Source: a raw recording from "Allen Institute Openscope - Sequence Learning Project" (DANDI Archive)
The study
Head-fixed mice on a running wheel passively watch three 2 s greyscale natural movie clips (A, B, C) while two-photon microscopy images four visual cortical areas at two depths each. Training sessions repeat A-B-C for 50 min, then give 20 min of random order. The collection was made to ask whether cortical neurons come to predict a learned sequence, and whether this is common to several areas.

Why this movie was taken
It is one of many recordings, not chosen for its content, from the random-order block (clips and grey screen) after 500 A-B-C repeats, 65 min into the session; one earlier training session is on record. Awake male mouse, 123 days old, Cux2-CreERT2;Camk2a-tTA;Ai93(TITL-GCaMP6f); posteromedial visual cortex (PM), 267 µm deep. GCaMP6f in upper-layer excitatory neurons brightens when a cell fires. Left: fluorescence, fixed contrast. Right: dF/F against each pixel's median in this clip, black 0%, white +35%, extra smoothing, dim pixels damped. Flickering speckle is noise. 142 frames over 59.32 s (about 0.42 s apart), each averaging 4 raw frames; 1.18 µm pixels; motion-corrected by the authors. Stimuli change every 2 s from 0.8 s; grey starts at -1.2, 10.8, 14.8, 18.8, 22.8, 28.8, 36.8, 46.8, 48.8, 56.8 and 58.8 s. Recorded running speed is 0 throughout.

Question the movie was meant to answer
Does fluorescence in PM change during the clip, where and when, and is any change related to clip identity, order or grey screen?

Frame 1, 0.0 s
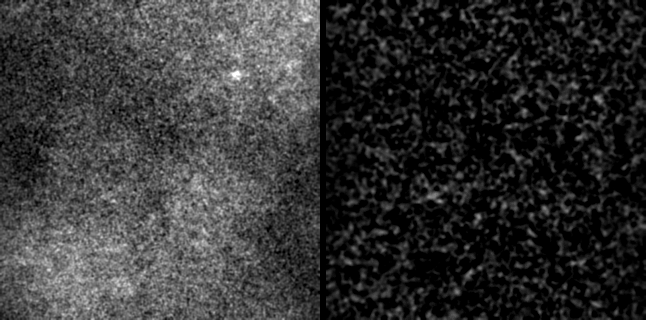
The tissue is layer 2/3 of PM, a higher visual area, in an awake, stationary mouse. Its Cux2-lineage excitatory neurons carry GCaMP6f: spikes open voltage-gated calcium channels, calcium binds the sensor, and fluorescence rises within tens to hundreds of milliseconds, then decays over roughly a second. A short burst should therefore span a few frames here, while single spikes may be missed. These pyramidal cells combine input from V1 and thalamus with local recurrent and feedback input, and in other recordings upper-layer firing is sparse. After 500 A-B-C repeats, random order tests whether cells respond to a clip itself, to its expected place in the sequence, or to grey screen.

At this moment the animal is 1.2 s into grey, and the population looks quiet: dF/F shows only scattered speckle, in the close-up too, with no soma-shaped rise. Baseline fluorescence is mostly a diffuse haze, probably neuropil (dendrites and axons) plus out-of-focus cells, with dim regions that may lie beneath surface vessels. One compact, roughly soma-sized body stands out, yet it has no matching dF/F signal, so it is near its usual level; it may be a cell with high resting calcium or strong sensor expression. One frame cannot exclude weak firing below the noise.

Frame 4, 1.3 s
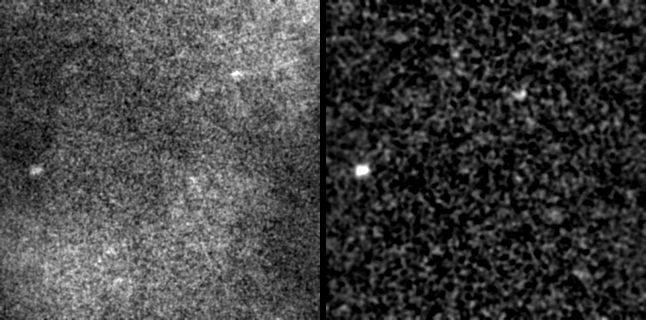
A few PM neurons become active as grey gives way to a clip, while most of the population stays quiet. One compact, probably somatic source, invisible at 0.4 s, exceeds the +35% display limit in the 0.8 s frame and stays there at 1.3 s. A fast rise and bright persistence fit a spike burst, with calcium entering faster than it is cleared and GCaMP6f released from it. A second, weaker source joins at 1.3 s, near the persistently bright body, which still shows no dF/F rise of its own.

The first rise coincides with clip onset at 0.8 s, so visual drive, relayed through V1 or thalamus, is a likely cause; a spontaneous burst could coincide by chance, and 0.42 s averaging hides the exact latency. The dF/F background also looks slightly raised at 1.3 s, possibly weak neuropil activation. One onset cannot separate clip identity from a general response to grey ending; repeats are needed.

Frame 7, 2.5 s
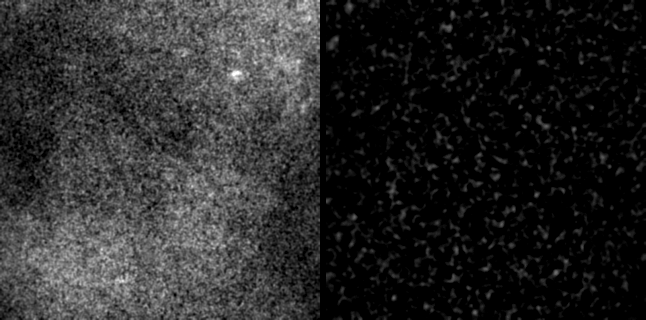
The active PM neurons fall silent while the same clip is still playing, so their firing was brief rather than sustained through the 2 s movie. The first cell is already dimmer at 1.7 s, leaves only a faint trace at 2.1 s and is at baseline by 2.5 s. That decline fits calcium being pumped out and buffered, then released from GCaMP6f, after spiking stopped around 1.3 s. The second source holds through 1.7 s, then is lost by 2.1 s. A third, at the field's edge, appears at 1.7 s and fades soon after. These staggered peaks could mean that different cells prefer different moments of the clip, though spontaneous firing remains possible.

The whole field also fades, from about 4% above its median brightness at 1.3 s to 2% below it at 2.5 s. In-focus structures stay equally distinct, so a focus shift is a poor explanation. Falling activity in the diffuse neuropil is possible, but so uniform a change could also be stray light from the screen as the clip's brightness changes. The persistently bright body remains without a dF/F rise.

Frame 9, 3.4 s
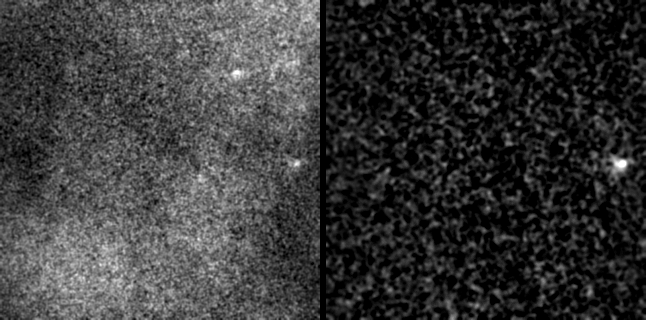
One PM neuron becomes strongly active soon after the switch to the next clip at 2.8 s, while the rest of the visible population stays near baseline. At 2.9 s only a weak, diffuse rise is present, about 16 µm from the place where the soma will appear; at 3.4 s the soma itself exceeds the +35% limit and stands out in raw fluorescence. A jump within one frame fits a spike burst loading GCaMP6f with calcium. The earlier patch, which persists as a faint halo beside the soma, may be its proximal dendrite, a neighbouring cell or local neuropil.

No grey precedes this switch, so a visual response would have to come from the new clip's content or the scene change, rather than from grey ending. A single event cannot separate these from order effects or chance firing. The whole field recovers from 2% below to nearly 3% above its median brightness, the second such rise about half a second after a clip begins. It could be neuropil responding to the clip or stray screen light; fine structure does not blur or sharpen, so focus is less likely. The persistently bright body still shows no dF/F rise.

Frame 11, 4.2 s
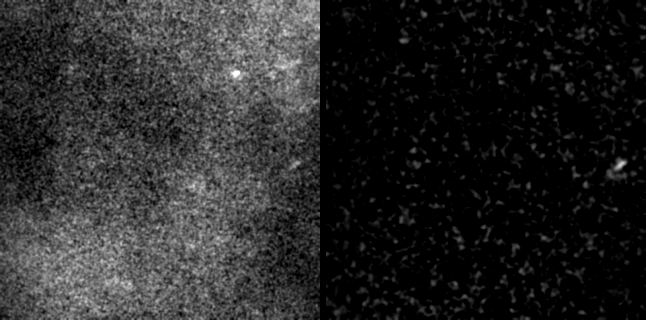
The active PM neuron has passed its peak but has not returned to baseline, so its strongest firing probably ended soon after 3.4 s, while this clip is still playing. Its dF/F falls from about a third above baseline at 3.4 s to about a fifth at 3.8 s, as expected when calcium is extruded and released from GCaMP6f, yet a clear signal remains at 4.2 s. That residue shows little further fall even though the surrounding fluorescence drops, so a few late spikes may be slowing the decay; sensor unbinding alone could also leave such a tail.

The signal also changes from a compact spot to a short oblique streak with a faint patch beside it. This could be part of the soma plus a proximal dendrite, but the shape is close to the noise. The dF/F background darkens across the whole field at 4.2 s, late in the clip, as it did late in the previous one. The persistently bright body stands out no more than at 3.8 s, so refocusing is not needed to explain the fall; lower neuropil activity or less stray screen light would both serve. No other neuron clearly joins.

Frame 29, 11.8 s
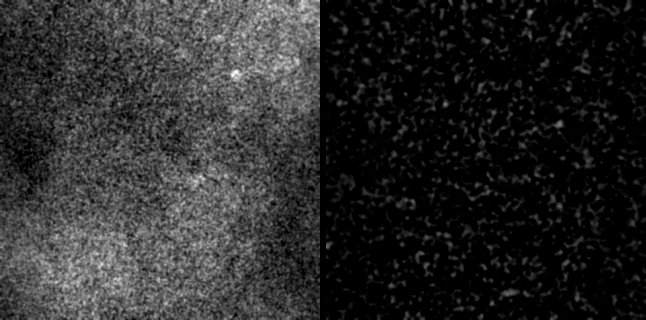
PM's upper-layer neurons take turns through the remaining clips, each firing briefly, and no active cell stands out 1.0 s into grey. A different, probably somatic source is bright at 5.5 s, 0.7 s into the clip that began at 4.8 s, with a weaker neighbour at 5.0 s; both are gone by 5.9 s. Another, in a distant part of the field, is bright only at 7.6 s, one near mid-field at 8.0-8.4 s, and one at the field's edge at 9.3 s. The neuron that was bright at 3.4 s rises weakly again at 10.1 s.

This turnover fits sparse coding, with changing image content probably recruiting different cells, though spontaneous firing could look similar. Events lie early, midway and late in clips, so scene change alone is a poor explanation. The quiet at 11.8 s could reflect lost visual drive, but 6.7 s looked as quiet during a clip.

The whole field is more regular than the cells. In each clip it rises near the start, then falls 2-4% below its median brightness by the end; in grey it settles after a small rise. A signal tied this closely to the stimulus suggests neuropil following the clip, which in mouse V1 responds more reliably than nearby somata (PMC5519560), or stray light from the screen.

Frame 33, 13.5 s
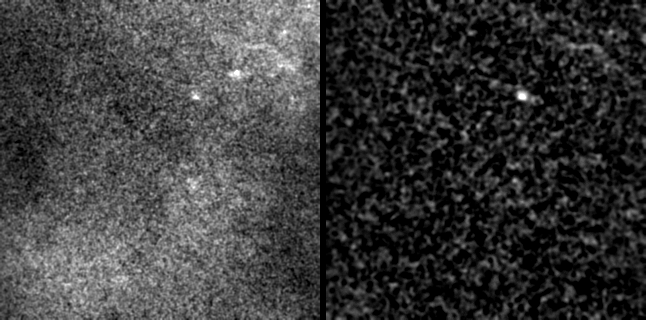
PM stays quiet through the rest of the grey period, then one neuron fires soon after the next clip, B, begins at 12.8 s. No source rises above the speckle through 12.6 s, and at 13.0 s the future site shows only a patch no stronger than noise. By 13.5 s a compact, probably somatic source near the persistently bright body exceeds the display limit and also stands out in raw fluorescence. Such a jump fits a short spike burst loading GCaMP6f with calcium.

This is the same cell that rose weakly at 1.3-1.7 s, 0.5-0.9 s into an earlier showing of clip B, so it has now fired twice at a similar delay in the same clip. That favours visual drive by something in B's content, although both showings also followed grey and the cell was silent when B ran at 6.8 s after another clip. Release from grey, an unreliable clip response and chance therefore remain open.

A thin, curved process, probably a dendrite or axon, also appears on the far side of the bright body. It may carry calcium, but the whole field brightens by about 3% too, as it did early in the previous B clips, so it may only be more visible. Nothing visibly links it to the active cell.

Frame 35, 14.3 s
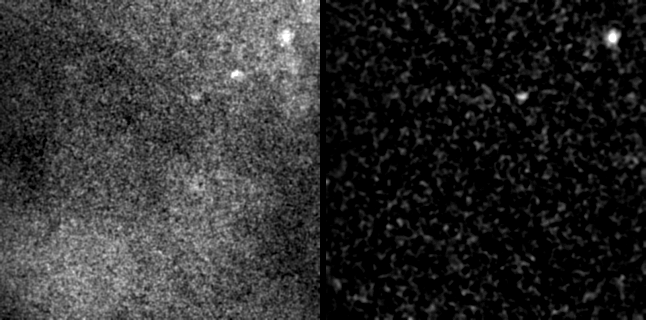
A second PM neuron fires while the first one's response decays, so activity passes between cells within the clip that began at 12.8 s. The new cell, nearer the field's edge, has no clear somatic rise at 13.5 s, exceeds the display limit by 13.9 s and stays bright at 14.3 s. That fits a strong burst with GCaMP6f still largely calcium-bound. The first cell holds through 13.9 s and is weaker but not gone at 14.3 s, as expected once spiking slows or stops. The second cell's later onset, about 0.7-1.1 s into the clip, suits a preference for later image content better than grey ending, though chance firing remains possible.

The curved process seen at 13.5 s lay beside the new cell and may be its dendrite. A diffuse patch there at 13.9 s is gone by 14.3 s, perhaps because thin dendrites clear calcium quickly; but whole-field dF/F falls and the persistent bright body sharpens, so a focus shift is equally plausible.

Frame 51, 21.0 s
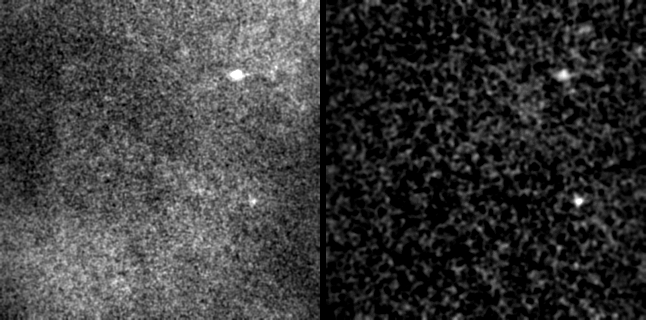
PM's neurons keep taking turns through grey and clips, and one small, probably somatic source fires in two successive grey periods. It exceeds the display limit at 16.4 s, 1.6 s into grey, decays through 17.2 s and is at baseline at 17.7 s. It rises again at 19.8 s, 1.0 s into the next grey, nearly vanishes at 20.2 s, then peaks at 20.6 s and is still bright at 21.0 s, just after clip A begins. The gap suggests two bursts rather than one sustained run. A delayed response to clip offset, input favouring grey, or spontaneous firing could explain it; no rise occurred in the 10.8-12.8 s grey. A different source at the field's edge also rises in grey, at 16.0 s.

Between those grey periods, another neuron fires strongly late in clip C, 1.3-1.7 s after its onset: it climbs through 18.1 s, peaks at 18.5 s and is nearly gone by 18.9 s, as grey returns. Its late onset suits a response to later image content better than one to scene change.

The persistently bright body now shows its first clear dF/F rise, near +19% at 21.0 s, suggesting that it is a live neuron responding near clip onset at 20.8 s. The field brightens too, but the body rises well above its surroundings.

The edge cell active at 14.3 s lasts until 15.1 s; both earlier cells are silent by 15.6 s.

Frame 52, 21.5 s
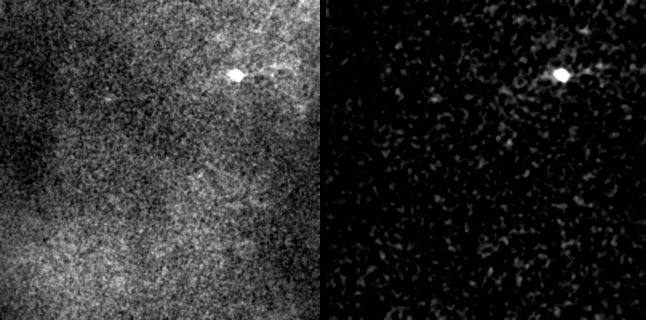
The persistently bright PM neuron now fires strongly, 0.7 s into clip A, which began at 20.8 s. Its rise grows from about +19% at 21.0 s to beyond the +35% limit across a soma-sized area, as expected if further spikes added calcium before GCaMP6f released the first load. The rest of the field's structure keeps its place and sharpness while the background falls, so focus alone is a poor explanation and the case that it is a live, responsive neuron is stronger. A thin process reaching away from it is clearer in raw fluorescence and faintly raised in dF/F. It is probably a dendrite carrying calcium, perhaps from backpropagating spikes.

The cell active in grey falls from about +27% to near the speckle in one frame. It has probably stopped firing, since GCaMP6f can lose a brief burst this fast, and the same cell also dropped out for one frame at 20.2 s. The bright neuron stayed silent at earlier clip onsets, including the only earlier showing of clip A, at 8.8 s, so neither grey ending nor clip A alone has driven it reliably.

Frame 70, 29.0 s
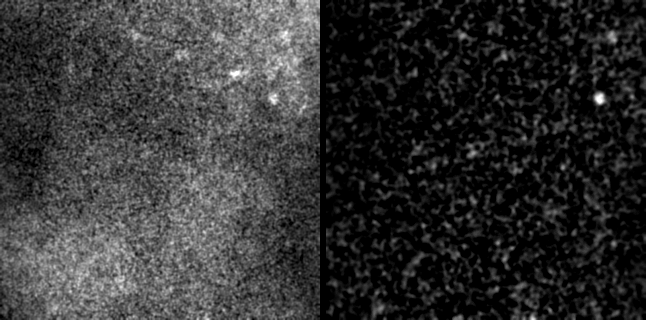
The bright PM neuron sustains its response through clip A, then falls silent in the grey that follows. Its signal stays beyond +30% from 21.5 to 23.1 s and reaches furthest outward at 22.3-22.7 s, so continued firing is likelier than one early burst. It drops to about +21% at 24.0 s and is near baseline by 25.2 s, fitting spiking that stops around clip offset at 22.8 s, then calcium clearance and sensor unbinding. When clip A returns at 26.8 s it rises by at most 8%, so clip A alone does not reliably drive it.

A second neuron, the one that fired late in clip C at 18.5 s, turns on late in clip A at 22.3 s and keeps climbing to 23.6 s, 0.8 s into grey, before almost vanishing at 24.0 s. Its firing therefore outlasts the clip and is not tied to one image. A third, small source rises in grey at 24.0 s and peaks at 24.8 s as the next clip starts. The cell active in the two earlier grey periods stays silent.

PM is quiet at 26.5 and 27.8 s despite visual input. At 29.0 s another compact, probably somatic source rises near the bright body, only 0.2 s into grey; its firing may have begun late in the clip. Other faint bodies show too, but this source rises well above its surroundings.

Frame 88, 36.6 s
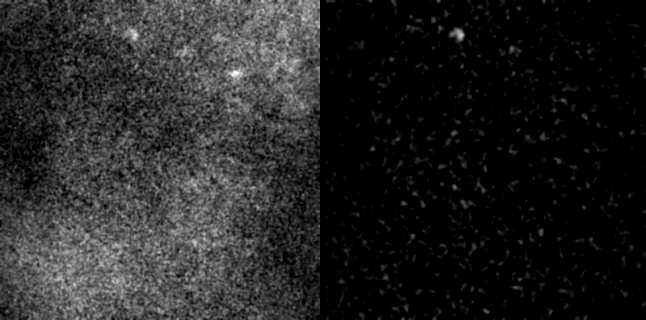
PM is active first in grey and then through three successive showings of clip C. At 29.4 s, 0.6 s into grey, four somata are raised together: the 29.0 s cell, the edge cell that fired at 13.9 s, another near the bright body, and weakly the neuron first seen at 3.4 s. Such a cluster without a clip on screen could be a response to clip offset or a spontaneous group event. Most are silent by 30.3 s, still in grey.

The strongest response here begins at 31.1 s, 0.3 s into the first C. The cell holds a bright plateau from 32.0 to 33.2 s, across the switch at 32.8 s, then declines and is near baseline by 35.3 s. Continued spiking fits this better than one early burst. Because the clip that follows is C again, the cell's silence through the rest of the second and third showings means that it does not simply prefer C; adaptation, a passing state or chance could explain one response in three.

The neuron first seen at 3.4 s reaches the display limit at 31.1 s, having begun to rise at 30.7 s around grey offset. The first cell of the clip, which fired in B at 0.8 s, fires again at 33.2 s, now in C. At 36.6 s, late in the third C, another soma rises moderately although the whole field is dim, so general brightening cannot explain it. The persistently bright neuron stays near its usual level.

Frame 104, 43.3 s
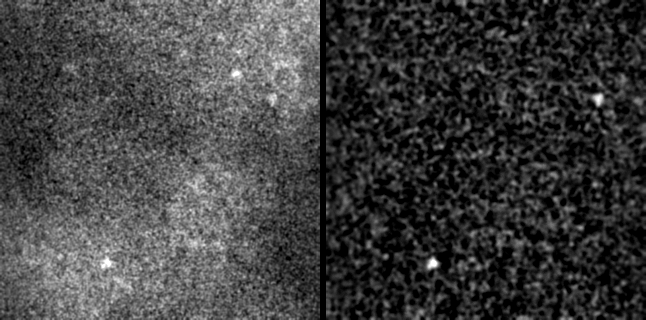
Two widely separated PM neurons become active together at 43.3 s, 0.5 s into clip B, after a mostly quiet stretch. Both are at baseline at 42.1 s, late in the previous clip; by 43.3 s they exceed or approach the +35% limit and stand out in raw fluorescence as compact, probably somatic bodies. Shared input from this clip could recruit both, and because clip C came just before, release from grey is not needed.

Neither cell is new or tied to B. The one far from the bright body fired at 5.5 s and again at 39.5 s, both times 0.7 s into clip C, and was weakly raised at 41.2-41.6 s, early in another C. It may respond to something that follows many clip onsets. The one nearer the bright body was brightest at 29.0 s, in grey. The whole field is 4% brighter at 43.3 s, just as at the same delay in the first B clip, which suggests clip-locked neuropil or screen light rather than a focus change; both somata stand well above it.

The soma active at 36.6 s still holds its level at 37.0 s and is silent 1.1 s into grey. Weak sources appear at 38.7 s, just before grey ends, and are lost by 40.0 s. The persistently bright neuron shows no rise, so neither grey ending nor visual input alone reliably drives these cells.

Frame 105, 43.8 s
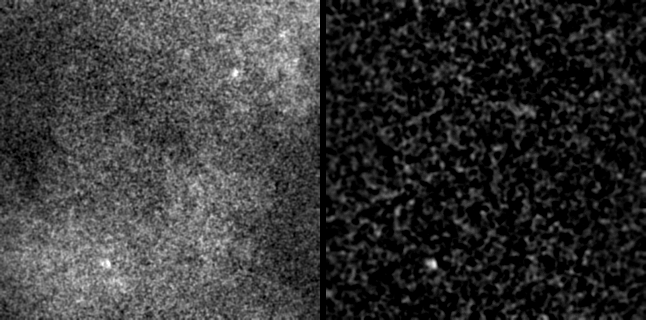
The two PM neurons that rose together now part ways 1.0 s into the clip. The cell far from the persistently bright body stays active: its soma is dimmer but still well above the speckle in dF/F and visible in raw fluorescence, as expected if firing has slowed and GCaMP6f is still partly calcium-bound, perhaps helped by a few later spikes. The cell nearer the bright body drops to noise level in both signals within one frame. GCaMP6f can lose the signal of a brief burst this quickly, so its firing was probably shorter. The whole field dims too, but by only about 2%, far less than the loss at this cell, and the fine structure does not change. Their joint onset remains only modest evidence for shared input from this clip.

Faint, thin streaks now show in dF/F away from both somata. They may be neurites, but they are barely above speckle, so they are weak evidence for dendritic calcium. No new soma joins, and the bright neuron remains near its usual level.

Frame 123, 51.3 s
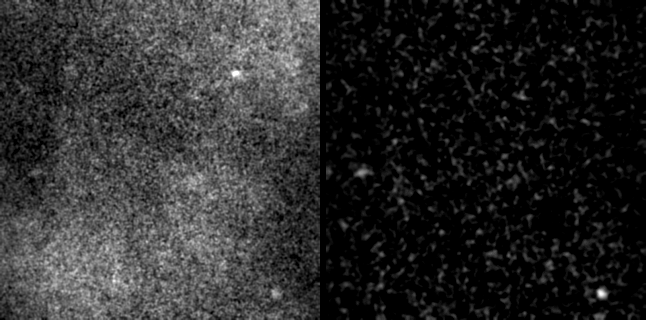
PM's neurons fire in a second showing of clip B, stay active one by one through 4 s of grey, and one then fires early in clip A. Two somata rise together at 45.4 s, 0.6 s into B. One is the edge cell that also fired 1.1 s into B at 13.9 s, and it stays bright at 45.9 s; the other, below the persistently bright body, exceeds the display limit and has mostly faded by 45.9 s. Neither rose in the B clip just before, so the edge cell may favour B but answers it unreliably.

Grey does not silence the population. The neuron first seen at 3.4 s is weakly raised at 47.5-48.0 s, joined by another at 48.0 s. A different soma rises at 49.2 s and reaches about +32% at 49.6 s, well into continuous grey. The neuron that opened the recording at 0.8 s fires at 50.5 s, in the last frame before clip A begins at 50.8 s, so A cannot have caused it. Such firing may be spontaneous or driven by internal input.

At 51.3 s, 0.5 s into clip A, that neuron is only decaying, while the cell weakly raised at 48.0 s becomes bright on the opposite side of the field. This second rise could be visual, but the same cell had been raised in grey. The bright neuron stays near baseline.

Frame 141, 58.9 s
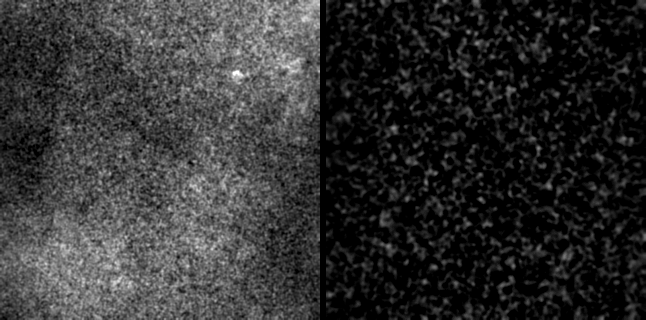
PM's active neurons drop out one after another, and the visible population ends quiet, 2.1 s into grey, after one late burst in that grey. Both cells raised at 51.3 s are at baseline by 52.6 s with their clip still playing, so their firing was probably brief.

At 53.4-53.8 s, 0.6-1.0 s into clip B, a compact, probably somatic source near the persistently bright body rises, then is gone by 55.1 s. This is the cell that fired 0.5-0.9 s into B at 1.3 s and 0.7-1.1 s into B at 13.5 s. Three responses at a similar delay make a preference for B plausible. Yet the cell stayed silent in the B clips at 6.8, 42.8, 44.8 and 54.8 s, and rose weakly at 52.2 s in clip A, so the response is unreliable at best.

Another soma fires at 58.1 s, 1.3 s into grey, reaching about +27% before fading at 58.5 s. It was not seen active before, and the earlier grey-active neuron stays silent, so different cells fire in different grey periods. The bright neuron never clearly repeats its 21 s response.

The whole field brightens by about 2% some 0.6-0.7 s into each B clip and falls by its end, then stays nearly flat in grey. This signal, neuropil or stray screen light, follows the clip more regularly than any cell.

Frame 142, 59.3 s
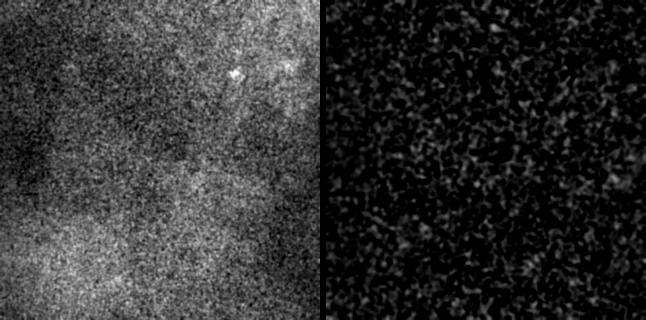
PM's visible upper-layer neurons stay quiet 2.5 s into continuous grey, with no new soma rising above the dF/F speckle. The previously grey-active neuron had been bright by 1.0-1.6 s into two earlier grey periods, so its silence here further weakens the idea of a dependable response to grey. The persistently bright neuron remains visible in raw fluorescence without a dF/F rise, consistent with calcium near its usual level. A faint oblique streak in dF/F is no stronger than neighbouring noise, so it is not evidence of dendritic calcium.

Without strong bursts, calcium probably stays too low for GCaMP6f to report, although isolated spikes, inhibitory neurons and cells at other depths would go unseen. Grey and moving clips alike have included quiet stretches, so this silence cannot be assigned to lost visual drive. It adds no test of clip identity or learned order.

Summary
PM's upper-layer excitatory neurons showed sparse, rotating activity on top of a weak, field-wide signal locked to the clips. About 20 somata gave some 35 calcium rises, usually lasting one to four frames, while the rest stayed near baseline. Spiking admits calcium, GCaMP6f binds it, and the signal fades as calcium is cleared, so each rise probably marks a burst or a longer run of firing.

Several cells fired more than once: one near the bright body at 1.3, 13.5 and 53.4-53.8 s, one at 0.8, 33.2 and 50.5 s, and one at 18.5 and 22.3-23.6 s. Two responses were long: the persistently bright neuron from 21.0 s to about 24 s, and another cell from 31.1 to 34.1 s. Pairs rose together at 43.3 and 45.4 s. Grey was not silent: cells fired at 16.4, 20.6, 24.0, 29.4, 49.6, 50.5 and 58.1 s.

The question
Yes, fluorescence changes, in scattered somata and across the whole field, and the two differ in how they relate to the stimulus.

The whole-field brightness follows the clip. About 0.8 s after onset it averages 2% above its median in B, 1% above in C and 2% below in A; all three fall below it by the end, while grey stays nearly flat after its first frame. Clip label and time since onset explain 64% of its variance; shuffling the labels never gave more than 47%. Similar curves appear in other recordings of this mouse and in some other mice. In-focus structure is largely stable, so focus is not the main cause. The change is almost as large in dim regions as in bright ones, so stray screen light is a serious alternative to neuropil activity.

Somatic rises show no clear preference for clips: about 1.1 new rises per clip and 1.4 per grey period, a difference within chance. Visual drive of most single cells is therefore unproven. The best candidate for clip selectivity fired in three of seven B clips, each time 0.5-1.1 s after onset, with one weak rise in A; among some 20 cells this is only suggestive. Order cannot be judged, because each trained transition (A to B, B to C, C to A) occurs only once.

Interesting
1. The clip-locked field signal may be neuropil, which in mouse V1 is more reliable than nearby somata (PMC5519560), or screen light. That it follows the clips is fairly sure; its source is not. Recording the same clips with the laser off, or in tissue without sensor, would decide.

2. The cell near the bright body may answer one moment of clip B unreliably, and the edge cell fired in two B clips (13.9, 45.4 s). Confidence is low. Averaging both over all B clips in the block, split by the preceding clip, would test identity against order.

3. Single long responses did not repeat. The bright neuron was high throughout one clip A but rose at most weakly in the other three, and the 31.1 s cell faded during the second of three C clips in a row. Adaptation, changing internal state or chance are possible; pupil video and many repeats would separate them. The bright neuron's high baseline could reflect strong expression or resting calcium, which decay speed and histology could check.

